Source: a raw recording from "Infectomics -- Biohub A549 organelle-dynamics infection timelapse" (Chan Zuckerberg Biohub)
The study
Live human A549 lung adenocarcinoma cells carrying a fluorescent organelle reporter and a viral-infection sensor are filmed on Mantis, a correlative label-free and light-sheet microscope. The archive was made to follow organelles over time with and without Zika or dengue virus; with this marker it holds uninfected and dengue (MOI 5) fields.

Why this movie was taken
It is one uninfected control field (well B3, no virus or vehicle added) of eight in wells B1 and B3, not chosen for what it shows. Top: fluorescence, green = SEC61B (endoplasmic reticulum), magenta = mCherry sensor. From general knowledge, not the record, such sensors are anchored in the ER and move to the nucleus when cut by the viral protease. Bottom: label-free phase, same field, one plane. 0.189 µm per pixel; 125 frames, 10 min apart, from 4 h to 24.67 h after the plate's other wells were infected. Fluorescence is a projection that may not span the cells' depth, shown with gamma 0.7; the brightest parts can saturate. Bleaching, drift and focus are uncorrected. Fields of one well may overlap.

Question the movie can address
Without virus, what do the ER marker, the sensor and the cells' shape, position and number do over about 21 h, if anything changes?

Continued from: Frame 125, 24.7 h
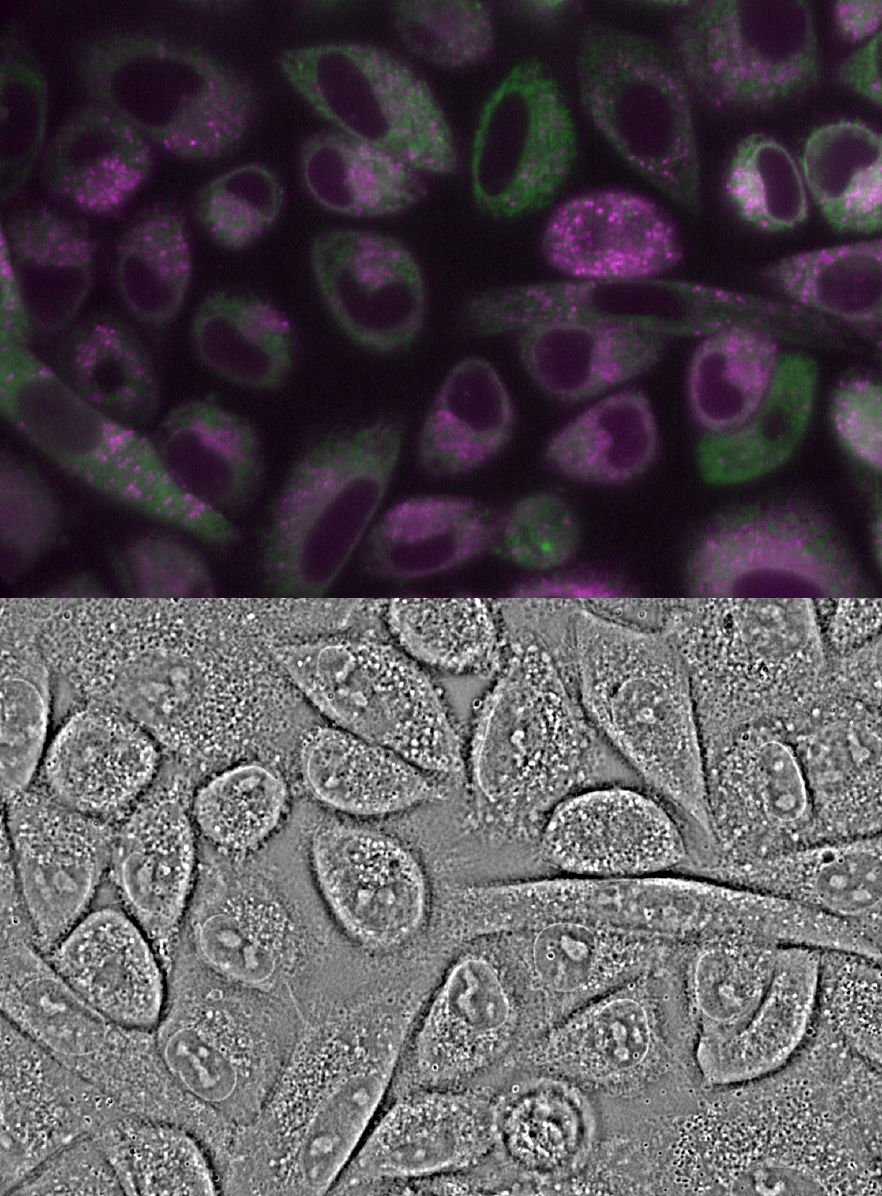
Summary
These A549 cells keep an ER network continuous with the nuclear envelope, traced by SEC61B, while holding the sensor largely outside nuclei, mostly in probably lysosomal puncta. The uninfected sheet proliferated: eight divisions completed in view by about 4.5, 10.8, 11.5, 12.5, 14.8, 16.3, 22.8 and 23.2 h. Two more, near 13.0 h at the lower edge and 15.8 h at the upper left, left one daughter in view, and a cell at the right edge probably divided near 23 h. Rounding cells excluded ER and puncta from the spindle zone. Daughters then respread, rewrapped their nuclei and, where resolved, went from lobed to smooth nuclei within about one to two hours, probably as chromatin merged and import resumed.

Between divisions, cells contracted, relaxed and changed direction; the elongated cell's nucleus shuttled 10–25 µm back and forth while its thin tip persisted. A vacuole shrank from about 10 µm to under 3 µm by 8.8 h. The very bright SEC61B cell at the lower edge, which had contracted and relaxed between 5 and 11 h, blebbed and died at 19.7 h, probably by apoptosis, leaving a remnant.

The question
The movie answers the question partly. Shape, position and number clearly change: compare 4.0 with 6.7 h for reshaping, 10.7 with 18.5 h for division, and 18.5 with 24.7 h for death. ER pattern changes with mitosis and cell thickness. No clearly resolved interphase nucleus accumulates sensor: in nuclei that could be outlined, its level stays near half that of the surrounding cytoplasm from start to end. In a dengue-infected field of the same experiment many nuclei fill with sensor by about 10.5 h, so this background is low against a working response. SEC61B falls by about 70% across the field, but by a similar amount in other wells, infected or not, and the brightest cells saturate at first; bleaching or another plate-wide effect explains this better than lost ER. Cells also enter and leave the field, so there is no true growth rate. One control field cannot show dengue-specific effects.

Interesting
Bright SEC61B patches appeared in the three dividing cells of 10.5–12.5 h, one outlasting cleavage, and sensor was raised in them too. They could be stacked mitotic ER, or an effect of reporter overexpression. I am confident of the patches and unsure of their structure. Correlative electron microscopy and endogenously tagged SEC61B would test this.

Nuclear sensor haze fell by more than half in 10 min as the oval cell lost its envelope at 10.3 h, while neighbours' did not, and returned in its daughters. Nuclei in a well lacking the sensor show no such haze. It is probably a small soluble pool released by virus-independent cleavage or leakage; mCherry can be cut from fusions inside lysosomes (PMC3931630). I hold this fairly firmly, though its source is unknown. Photobleaching nuclei, blotting for fragments and an uncleavable sensor would test it.

By 24.7 h, many interphase cells look more compact, with sharper phase borders and gaps between them, than at 4.0 h. Phase contrast also rises in the other wells examined, infected or not, so a plate-wide cause such as crowding, medium depletion, light stress or focus is likelier than anything local. Unilluminated wells, varied light doses and seeding densities would separate these.

